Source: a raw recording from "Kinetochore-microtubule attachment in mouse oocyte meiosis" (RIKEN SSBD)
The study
The authors image live mouse oocytes in meiosis I and ask how the stability of kinetochore-microtubule attachments is regulated, looking at Aurora B/C kinase, the phosphatase PP2A-B56 and the stretching of bivalents (paired homologous chromosomes).

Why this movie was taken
It is one of many oocytes filmed to compare green fusions of Nsl1, a kinetochore protein, and of the phosphatase subunit B56ε. The caption lists mNeonGreen-Nsl1, PP2A-B56ε-mNeonGreen and PP2A-B56ε-mNeonGreen-Nsl1; the file name lists only the first and last. Which one this oocyte expressed is not recorded. Joining B56ε to Nsl1 was presumably meant to place the phosphatase at kinetochores. Left: green is the fusion, magenta is H2B-mCherry (chromosomes), a confocal maximum projection of 17 planes 1.5 µm apart, so depth is lost and overlaps may be only apparent. Right: transmitted light, middle plane only. Field 30 µm, 0.068 µm per pixel; 60 frames about 15.1 min apart, 0 to 891.4 min, so fast events fall between frames. The stage at time 0 is not recorded, and no treatment is stated. Whole-field jumps are probably re-centring. Images are smoothed, with fixed contrast and uncorrected bleaching; a weak channel may show mostly background.

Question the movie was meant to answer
With this green fusion present, where is it seen, and how do the chromosomes move and arrange themselves over time?

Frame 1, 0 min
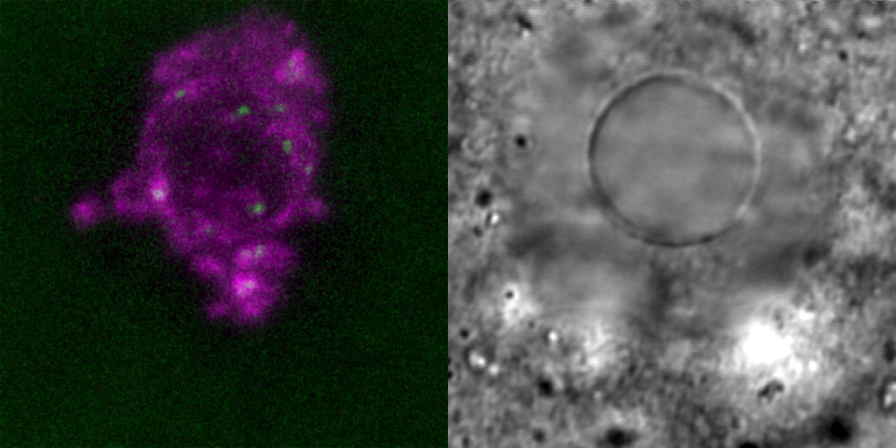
This mouse oocyte is still in prophase I arrest, or only just leaving it, with its chromosomes inside an intact nucleus (the germinal vesicle). The smooth sphere in transmitted light, about 11 µm across, is the nucleolus rather than the whole nucleus; the even, granule-free zone around it is nucleoplasm. H2B-mCherry shows chromatin wrapped around the nucleolus with clumps and strands reaching outward, resembling the "surrounded nucleolus" state that, in other work, marks transcriptionally quiet oocytes competent to mature. Individual bivalents cannot yet be resolved.

About ten fusion foci sit on chromatin, some along the nucleolar rim and others in the brighter clumps. They are probably centromeres, several clustered together, since mouse oocytes carry 20 bivalents. Kinetochore components are therefore apparently in place before any spindle exists, although this pattern cannot tell Nsl1 alone from B56ε-Nsl1.

Normally, the nuclear envelope breaks down, chromosomes condense, and a spindle assembles without centrioles. Kinetochores then capture microtubules, and bivalents stretch, align and finally separate. Aurora B/C phosphorylation loosens attachments, whereas PP2A-B56 opposes it and stabilises them. The experiment probes whether extra phosphatase tethered at kinetochores changes how chromosomes attach and arrange themselves.

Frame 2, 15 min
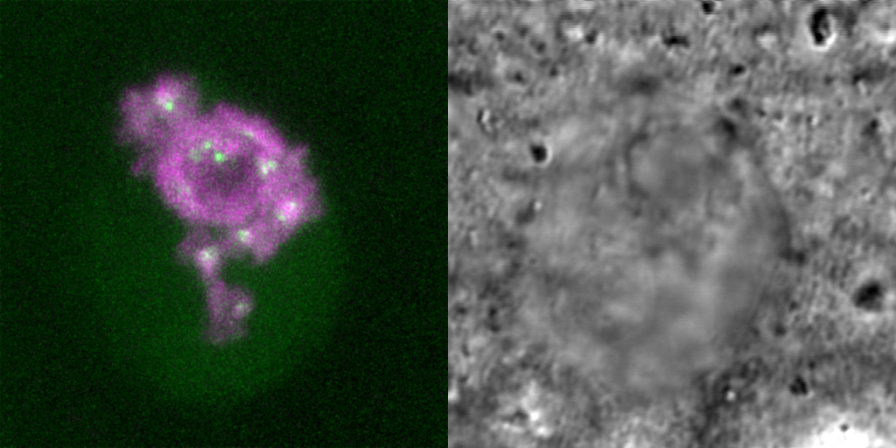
The oocyte is now clearly resuming meiosis, so the first frame probably caught the end of prophase arrest. Its nucleolus is disassembling: the crisp 11 µm sphere has become a faint body roughly half as wide. The surrounding chromatin has drawn in to a smaller, brighter H2B ring with clumps trailing from it, consistent with loss of its nucleolar scaffold plus early condensation. In other work, rising CDK1 activity drives these steps.

The fusion now also forms a diffuse pool filling a round area about 18 µm across, absent before, which matches the granule-free nuclear zone. It has probably entered by nuclear import or through an envelope starting to leak. The pool's confinement suggests some barrier remains, but the zone's blurred margin leaves open whether breakdown has begun.

Fusion foci remain on chromatin and several look brighter, perhaps because centromeres are recruiting from this pool or clustering. No aligned chromosomes or resolved bivalents are visible yet.

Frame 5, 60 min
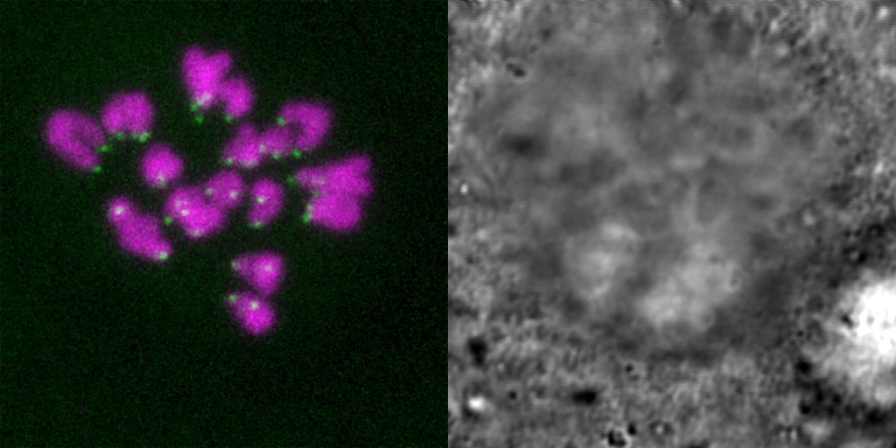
The nuclear envelope broke down between 15 and 30 min, and the oocyte is now in early prometaphase I. By 30 min the fusion's diffuse nuclear pool had gone, presumably diluted into the cytoplasm, while H2B chromatin had collapsed into a dense mass with no open nucleolar ring. Condensation then resolved separate bivalents by 45 min, and by 60 min they had scattered from about 16 to over 20 µm across. Some still overlap in projection, so not all 20 can be counted.

The clustered fusion foci have split into many small ones at bivalent tips, where kinetochores belong on mouse telocentric chromosomes, supporting the earlier reading. Several arched bivalents hold both feet inward with arms outward. In other work, bivalents spread this way over a growing microtubule ball, so unlabelled microtubules are probably pushing arms outward. One bivalent carries foci at opposite ends, but no plate exists, and stable biorientation cannot be inferred.

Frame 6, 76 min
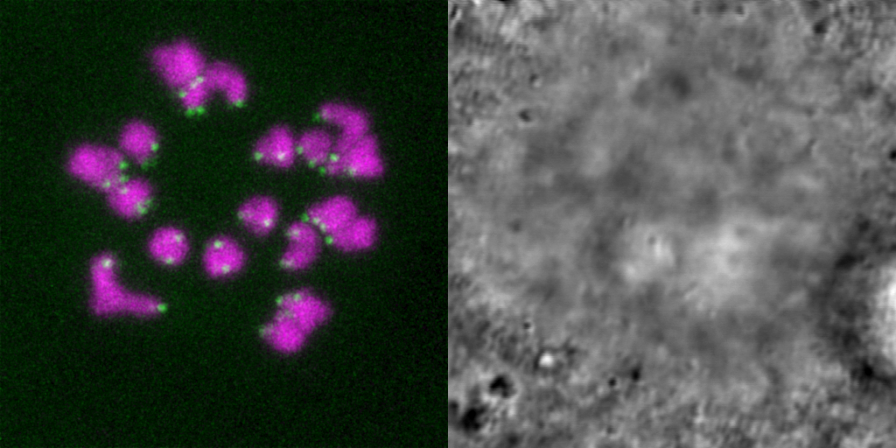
The bivalents are rearranging from a scattered cluster into a ring, a new step in prometaphase I. Between 60 and 76 min they left the middle, opening a chromosome-free area about 7–8 µm across, while their overall spread stayed near 21 µm. A complete shell of chromosomes should still show some over the centre in projection, so the arrangement is more probably a belt seen roughly end-on. In other work, mouse oocyte bivalents form such a "prometaphase belt" around the early spindle before aligning; unlabelled microtubules probably fill this gap.

Most fusion foci on the outer bivalents face the gap with chromosome arms outside, as expected if kinetochores contact central microtubules while arms are pushed away. One bivalent, probably the one with foci at opposite ends at 60 min, is now bent into an L, with a focus leading its thin, drawn-out arm. That suggests kinetochore pulling, but most bivalents remain compact and unstretched, so stable biorientation is not evident.

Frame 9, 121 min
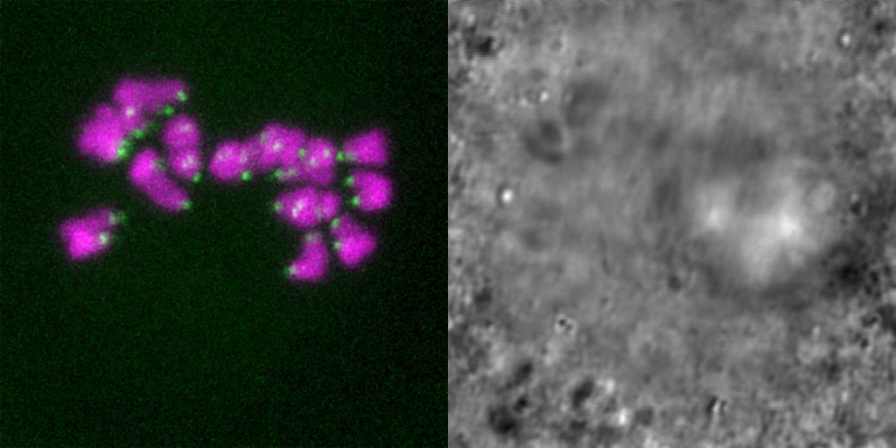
The oocyte is still in prometaphase I, and its bivalents are rearranging without reaching a plate. The ring persisted at 91 min, then its lower side moved across the central gap by 106 min, leaving an open arch by 121 min. The spread fell from about 21 to 14 µm along one axis but stayed near 22 µm along the other. The belt may have tilted toward a side view, or bivalents may have slid along the unlabelled spindle; a projection cannot separate these.

The L-shaped bivalent progressively folded up, and both its foci now face the centre. If kinetochores had been pulling it apart, that stretch was lost, so its attachments were probably not stably bioriented. In other work, repeated loss and correction of attachments is normal at this stage.

Fusion foci remain at kinetochores, and many outer bivalents still hold them inward. One inner bivalent is now about 5 µm long, possibly beginning to stretch, but most remain compact.

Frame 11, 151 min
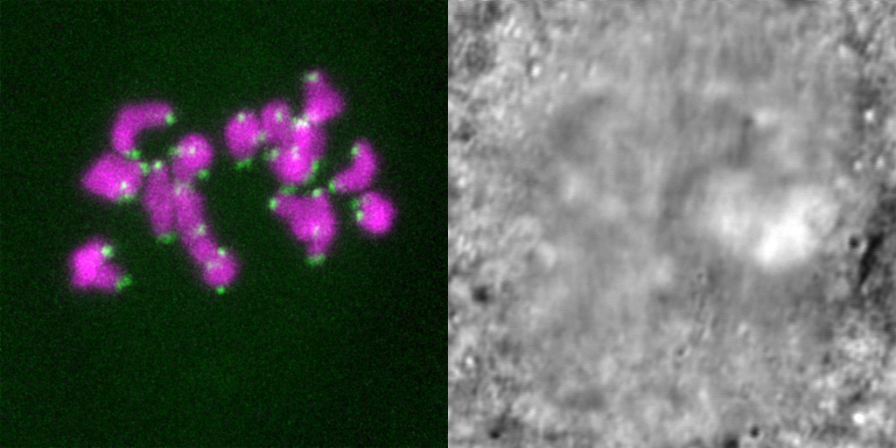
The oocyte remains in prometaphase I: its bivalents briefly gathered into a band, then spread apart again without forming a stable plate. At 136 min all but one lay within about 7 µm across the band; by 151 min they covered about 15 µm, while the long axis stayed near 21–22 µm. Either the belt turned edge-on and tilted back, or bivalents slid along the unlabelled spindle.

Attachment states now look mixed. Two slender neighbouring bivalents, one about 5 µm long, lie roughly parallel with fusion foci near opposite ends, across the band's long axis. Their kinetochores may be starting to pull toward opposite poles. The longer chain of chromatin is probably two bivalents touching, since it carries internal foci. By contrast, an arched bivalent and the isolated one still turn both kinetochores inward, the latter with its feet splayed wider than at 136 min, so neither is clearly bioriented. The fusion stays kinetochore-bound throughout.

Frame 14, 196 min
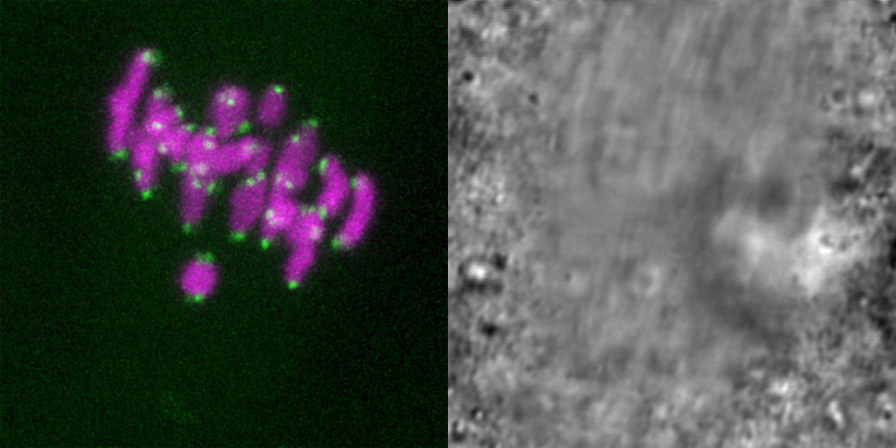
The bivalents are now biorienting: in this late prometaphase I oocyte, most are being drawn out along a shared axis. At 166 min they still surrounded a central gap, several of them arched; by 181 min they had gathered into a band, and by 196 min most lie roughly parallel across it, slender, with fusion foci at opposite ends. The longest spans about 7 µm, against about 5 µm earlier, so a change of viewing angle alone is unlikely to explain it. Kinetochores are probably pulling homologues toward opposite poles while chiasmata resist. Faint striations in the clear zone run roughly the same way and may be spindle fibres.

Alignment is incomplete. One bivalent lies across its neighbours, and a compact one sits about 2 µm off the band, foci opposed but unstretched, so probably under little tension. It probably separated from the chain seen at 151 min, supporting the two-bivalent reading. The fusion remains at kinetochores throughout this stretching.

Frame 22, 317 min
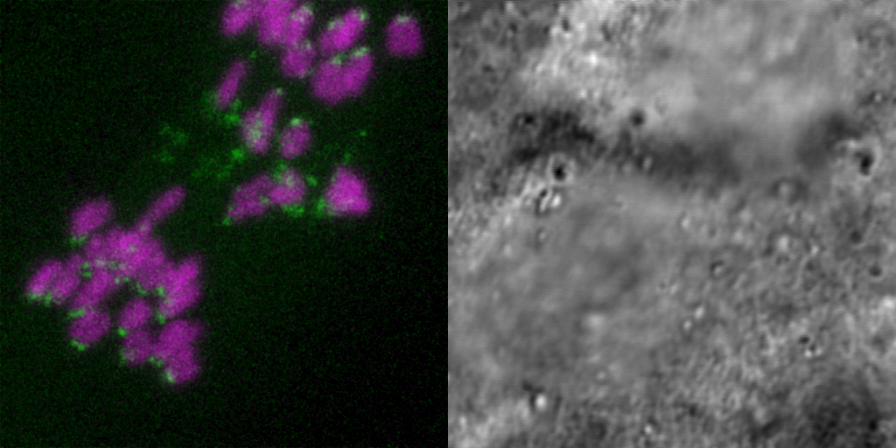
The oocyte entered anaphase I between 302 and 317 min, roughly five hours after envelope breakdown. Until then its bivalents stayed biorienting and stretched further, packing into long parallel rods under probable kinetochore tension, while the spindle, traced by its striations, turned between 272 and 302 min. Alignment never finished: the off-band bivalent was still at the edge at 302 min. Anaphase nevertheless began, as a weak oocyte spindle checkpoint permits in other work; tethered phosphatase could also have dampened it, if present.

Separase cleavage of arm cohesin probably released homologues into two chromosome groups, now about 17 µm apart. One is fairly compact; the other is cut off by the field edge and scattered, with several chromosomes trailing in the gap, suggesting lagging or uneven segregation. Fusion foci are dimmer, though some still lead chromosomes outward, and irregular patches lie between the groups without H2B, possibly on the spindle midzone. A dark band in transmitted light may be a furrow or the cell's edge.

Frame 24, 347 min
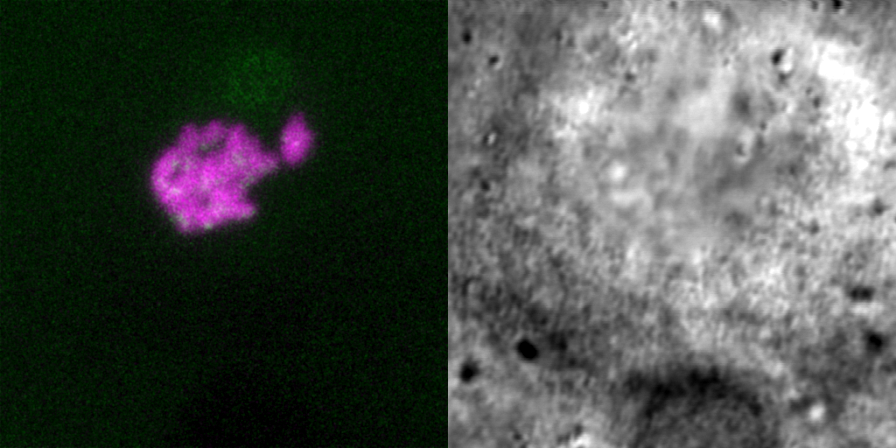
The oocyte is passing from anaphase into telophase I, and its central spindle seems to have been gathered into a midbody-like structure. The fusion's scattered midzone patches gave way by 332 min to a bright, H2B-free disc about 6 µm across with streaky texture, which had nearly faded by 347 min. Probably the closing furrow bundled midzone microtubules, seen almost end-on, which then disassembled or left the imaged depth; an unrelated aggregate is less likely. In other work B56 phosphatase acts at the central spindle, so this hints at B56ε-Nsl1 without proving it.

Two chromosomes lay against the disc at 332 min, supporting lagging. By 347 min only one was still separate, beside the main group; the other had joined it or left view. The visible group, probably the oocyte's own set, shrank from about 10 to 8 µm and merged without decondensing. Its kinetochore foci are faint. The partner set, presumably in the polar body, is out of view, so equal segregation cannot be judged.

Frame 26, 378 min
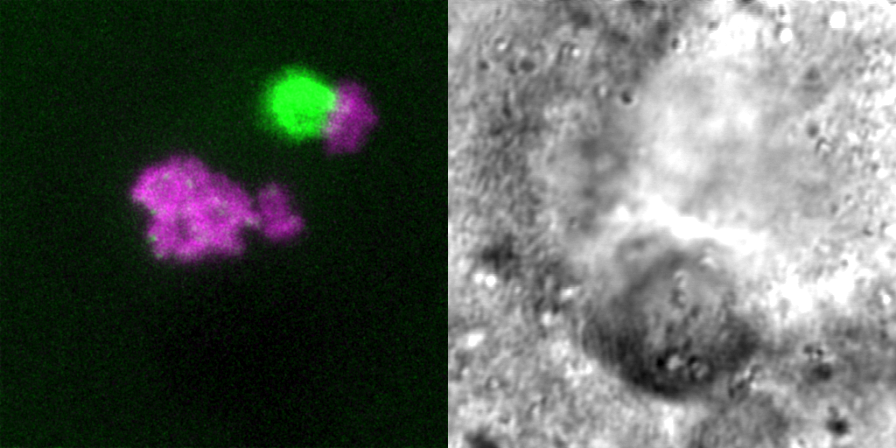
The oocyte's midbody-like structure has persisted through telophase I, so its fading at 347 min was more probably a loss of depth than disassembly, correcting my earlier suggestion. The fusion-rich disc returned at 363 min and is intense at 378 min, about 5 µm across, and a second H2B mass beside it brightened over the same frames. This parallel return suggests that both re-entered the imaged depth, although further fusion recruitment to the disc cannot be excluded.

The second mass is probably the partner chromosome set in or entering the polar body, perhaps only partly captured; at about 3 by 5 µm, it could also be stranded chromosomes. Equal segregation therefore remains unproven.

The larger set stays condensed, as expected when oocytes pass to meiosis II without rebuilding a nucleus. Its straggler now joins it by a narrow neck and looks broader, possibly from rotation or more than one chromosome. Faint fusion foci persist at its kinetochores.

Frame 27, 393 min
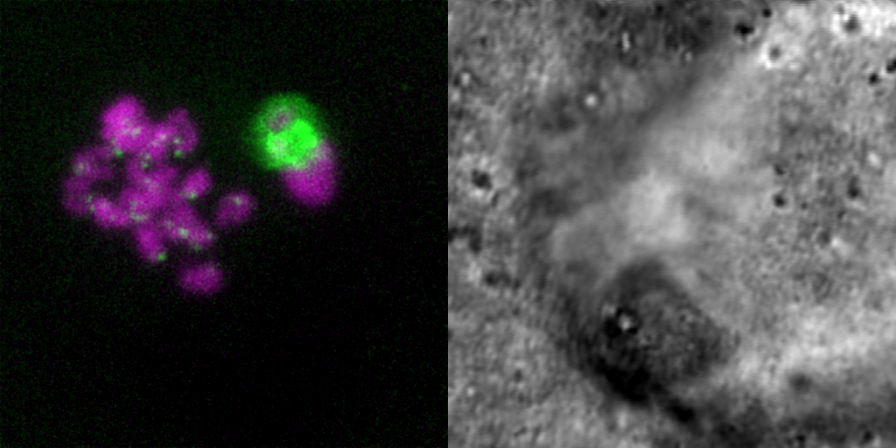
The oocyte has probably entered prometaphase II without an interphase. The compact chromosome mass at 378 min, about 8 by 7 µm, has opened within one frame into separate condensed chromosomes spread over about 13 µm. In other work, CDK1 activity rebounds after anaphase I and a new spindle assembles around the chromosomes; its unlabelled microtubules are probably pushing these apart. They form no plate, and overlap prevents counting 20.

Fusion foci are again distinct, many near chromosome ends and some as close pairs that may be sister kinetochores. Recruitment may have resumed, although dispersal and a changed viewing angle also make foci easier to resolve. Two chromosomes now lie outside the cluster; one or both may come from the earlier straggler.

The midbody-like disc is no longer uniformly intense: a bright core about 3 µm across sits in a weaker halo with a small hollow, suggesting it is reorganising or starting to lose fusion. The smooth H2B mass beside it shows no clear foci, so its identity remains uncertain.

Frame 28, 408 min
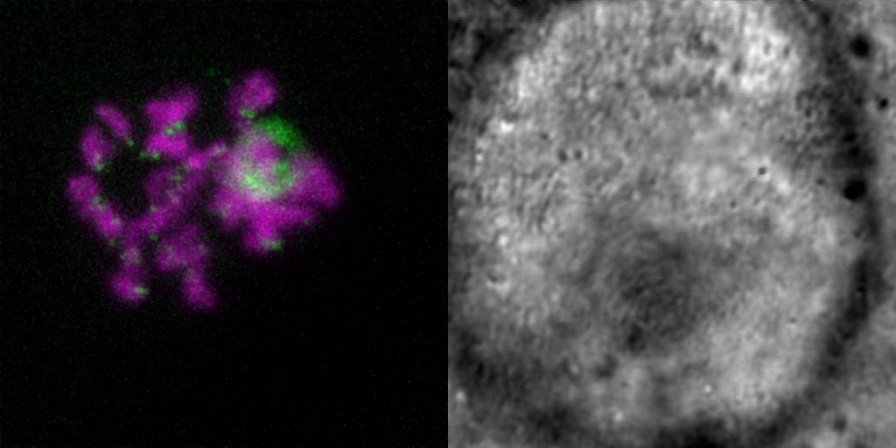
The oocyte's own chromosomes are spreading further in probable prometaphase II. The tangled cluster at 393 min now has single chromosomes around a clear gap about 3 by 5 µm. Several bordering the gap keep fusion foci at their inner tips with arms outward, echoing the meiosis I belt, so unlabelled spindle microtubules probably occupy it. No plate exists, and the two outlying chromosomes can no longer be traced.

The second H2B mass is now much larger and lobed, with a few foci at its edges. Such growth in 15 minutes points mainly to the imaged depth now including more of it: the transmitted-light plane also changed, showing a rounded outline nearly 30 µm across, perhaps the polar body or a cap of the oocyte. This favours a partner chromosome set over a few stranded chromosomes, although some oocyte chromosomes may overlap it.

The midbody-like disc is now a dimmer, patchy ring overlapping that chromatin. Its fusion may be dispersing, but the depth change could also explain the dimming.

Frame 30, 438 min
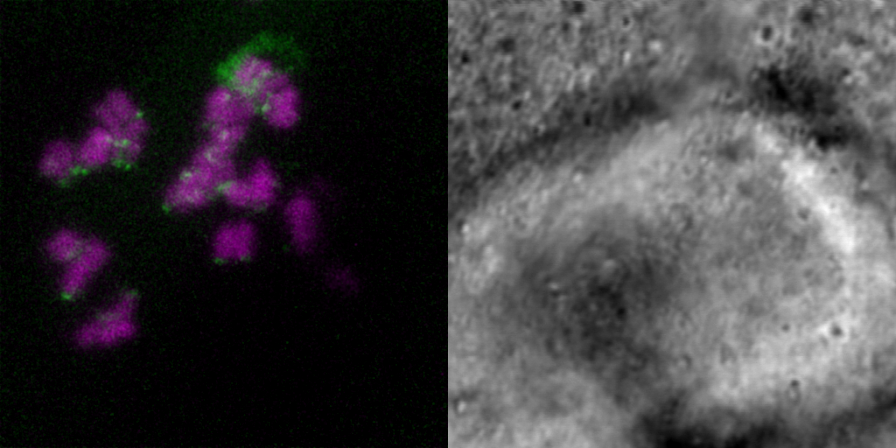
The oocyte and polar body chromosome sets now overlap in projection, both condensed, and neither forms a metaphase II plate. At 423 min single chromosomes string out over more than 25 µm around a dense central mass. Much of the string follows a band of slightly higher diffuse fusion, which would fit oocyte chromosomes spreading along an unlabelled spindle in prometaphase II; the dense mass overlaps the last of the midbody-like fusion and is probably the polar body's set. By 438 min that mass is gone and fewer chromosomes remain, in loose groups and a chain about 20 µm across. Some lie over a smoother, fusion-poor compartment, probably the polar body, so its set may be loosening too. Such rapid change suggests both movement and a different depth being imaged, and single chromosomes cannot be traced between the sets.

The fusion's midbody-like patch, indistinct at 423 min, is now a weak cap at the chain's end. It lies where the boundary between granular cytoplasm and the smoother compartment is interrupted, fitting a remnant in the neck joining oocyte and polar body. In other work, mouse oocyte midbodies carry such a cap on their oocyte side, bulging toward the polar body (PMC10602078).

Fusion foci persist at chromosome edges, some paired, so kinetochores retain it despite the disorder.

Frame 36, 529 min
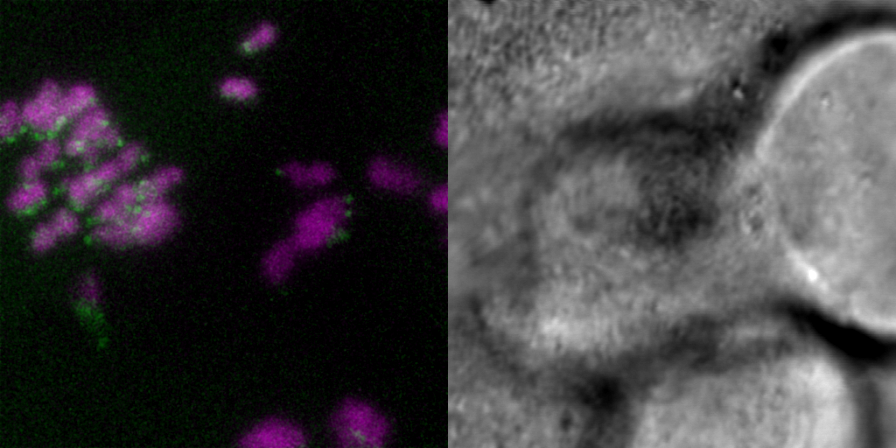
The polar body is splitting into two rounded lobes while the oocyte gathers its own chromosomes into a separate cluster. A cleft formed in the smooth compartment by 468 min and deepened until two distinct lobes stood apart at 499 min. Polar body fragmentation or division is common in mouse, and cortical actomyosin probably drives it here. Scattered chromosomes move with each lobe, and one group lingers near the junction, without any preceding plate or visible anaphase.

The two sets can now be told apart: the oocyte's lies in granular cytoplasm holding more diffuse fusion, the polar body's mostly over the smooth, fusion-poor lobes. Some chromosomes seen scattered at 453 min were therefore already the polar body's.

The oocyte's cluster, over 12 µm across, holds many short condensed chromosomes, now roughly parallel, with fusion foci between them. By 529 min the fusion also shows faintly along their arms, but hardly at all on polar body chromosomes. Prometaphase II is likely, but there is no clear plate, and two small chromosomes lie several micrometres away.

The midbody-like fusion signal narrowed to a streak at 453 min, then vanished. A weak patch near faint H2B at 529 min could be its remnant. Kinetochore foci persist in both sets.

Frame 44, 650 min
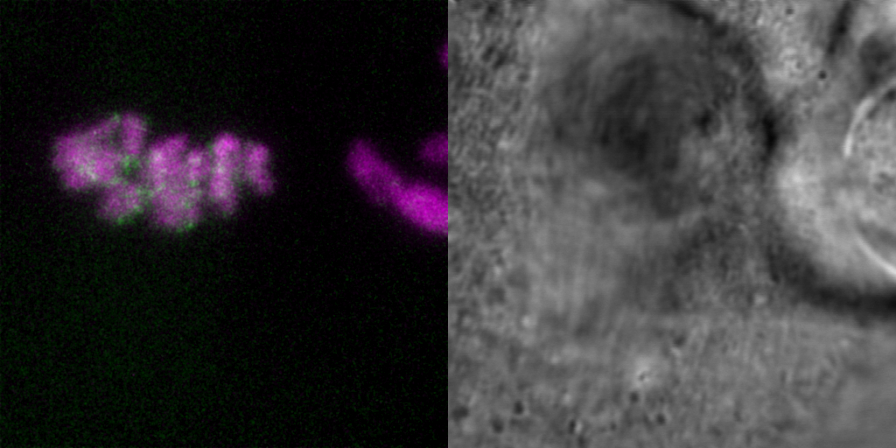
The oocyte has organised its chromosomes into a metaphase II-like plate. Its irregular cluster formed a double-width band by 604 min, and by 650 min the chromosomes lie side by side in a plate about 15 by 8 µm. Faint striations crossing the plate nearly at right angles at 635 min may be spindle fibres, so kinetochore attachments have probably begun balancing the chromosomes between two poles. This supports prometaphase II at 529 min. In other work, mouse eggs then arrest through Emi2 inhibition of the APC/C, but these frames are too few to show arrest.

Alignment may be incomplete: two small chromosomes with foci stayed about 9–10 µm off the plate through 619 min, one remained at 635 min, and neither was seen joining.

The fusion is spreading over the oocyte's chromosomes as a whole: signal along the arms has risen since 529 min, so the foci stand out less although the fusion has not been lost. Polar body chromosomes of similar H2B brightness show almost none, so this is not H2B signal leaking into the fusion channel. They instead merged into smooth H2B masses, through a ring-like form, and lost visible foci, suggesting kinetochore disassembly with nuclear re-formation or degeneration. The midbody-like remnant faded, and its neighbouring H2B proved to be a chromosome bearing foci.

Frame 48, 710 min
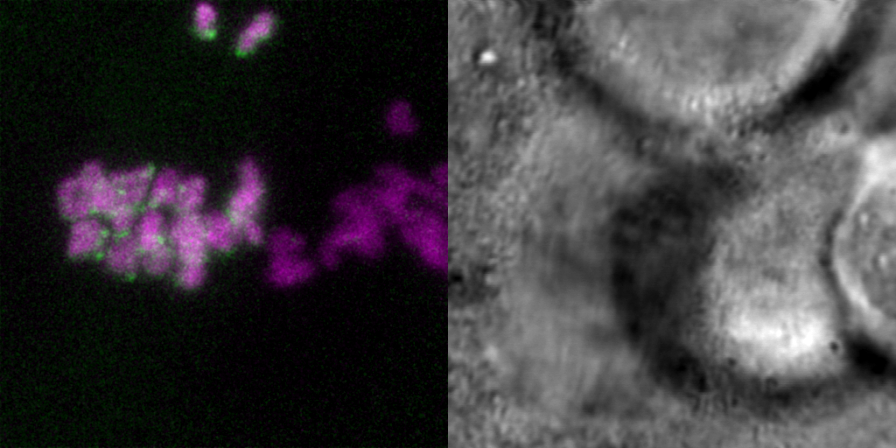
The oocyte is holding its metaphase II-like plate without entering anaphase II. Its main chromosome group stays about 14 by 9 µm with no separating halves, and faint striations still run roughly perpendicular to it. An hour without separation fits metaphase II arrest but is too short to prove it. Fusion foci persist, many between two chromosome rows, perhaps marking sister kinetochores near the equator, although a tilted plate could also place them there. They sit on a chromosome-wide fusion signal that keeps rising, so the fusion now coats whole chromosomes as well as kinetochores.

Alignment remains incomplete. Two small condensed chromosomes lie about 7–8 µm off the plate without approaching it; they are probably the pair already off the same face at 604–619 min. One swivels between frames, so its kinetochores probably lack stable bipolar attachment. Both overlap a polar body lobe in projection, but their foci and the fusion along their arms match the plate, marking them as probable oocyte chromosomes at another depth.

The polar body chromatin, still without clear foci or arm signal, breaks from a smooth band into uneven clumps, one of which passed through a ring and a C shape. That favours degeneration over orderly nuclear re-formation.

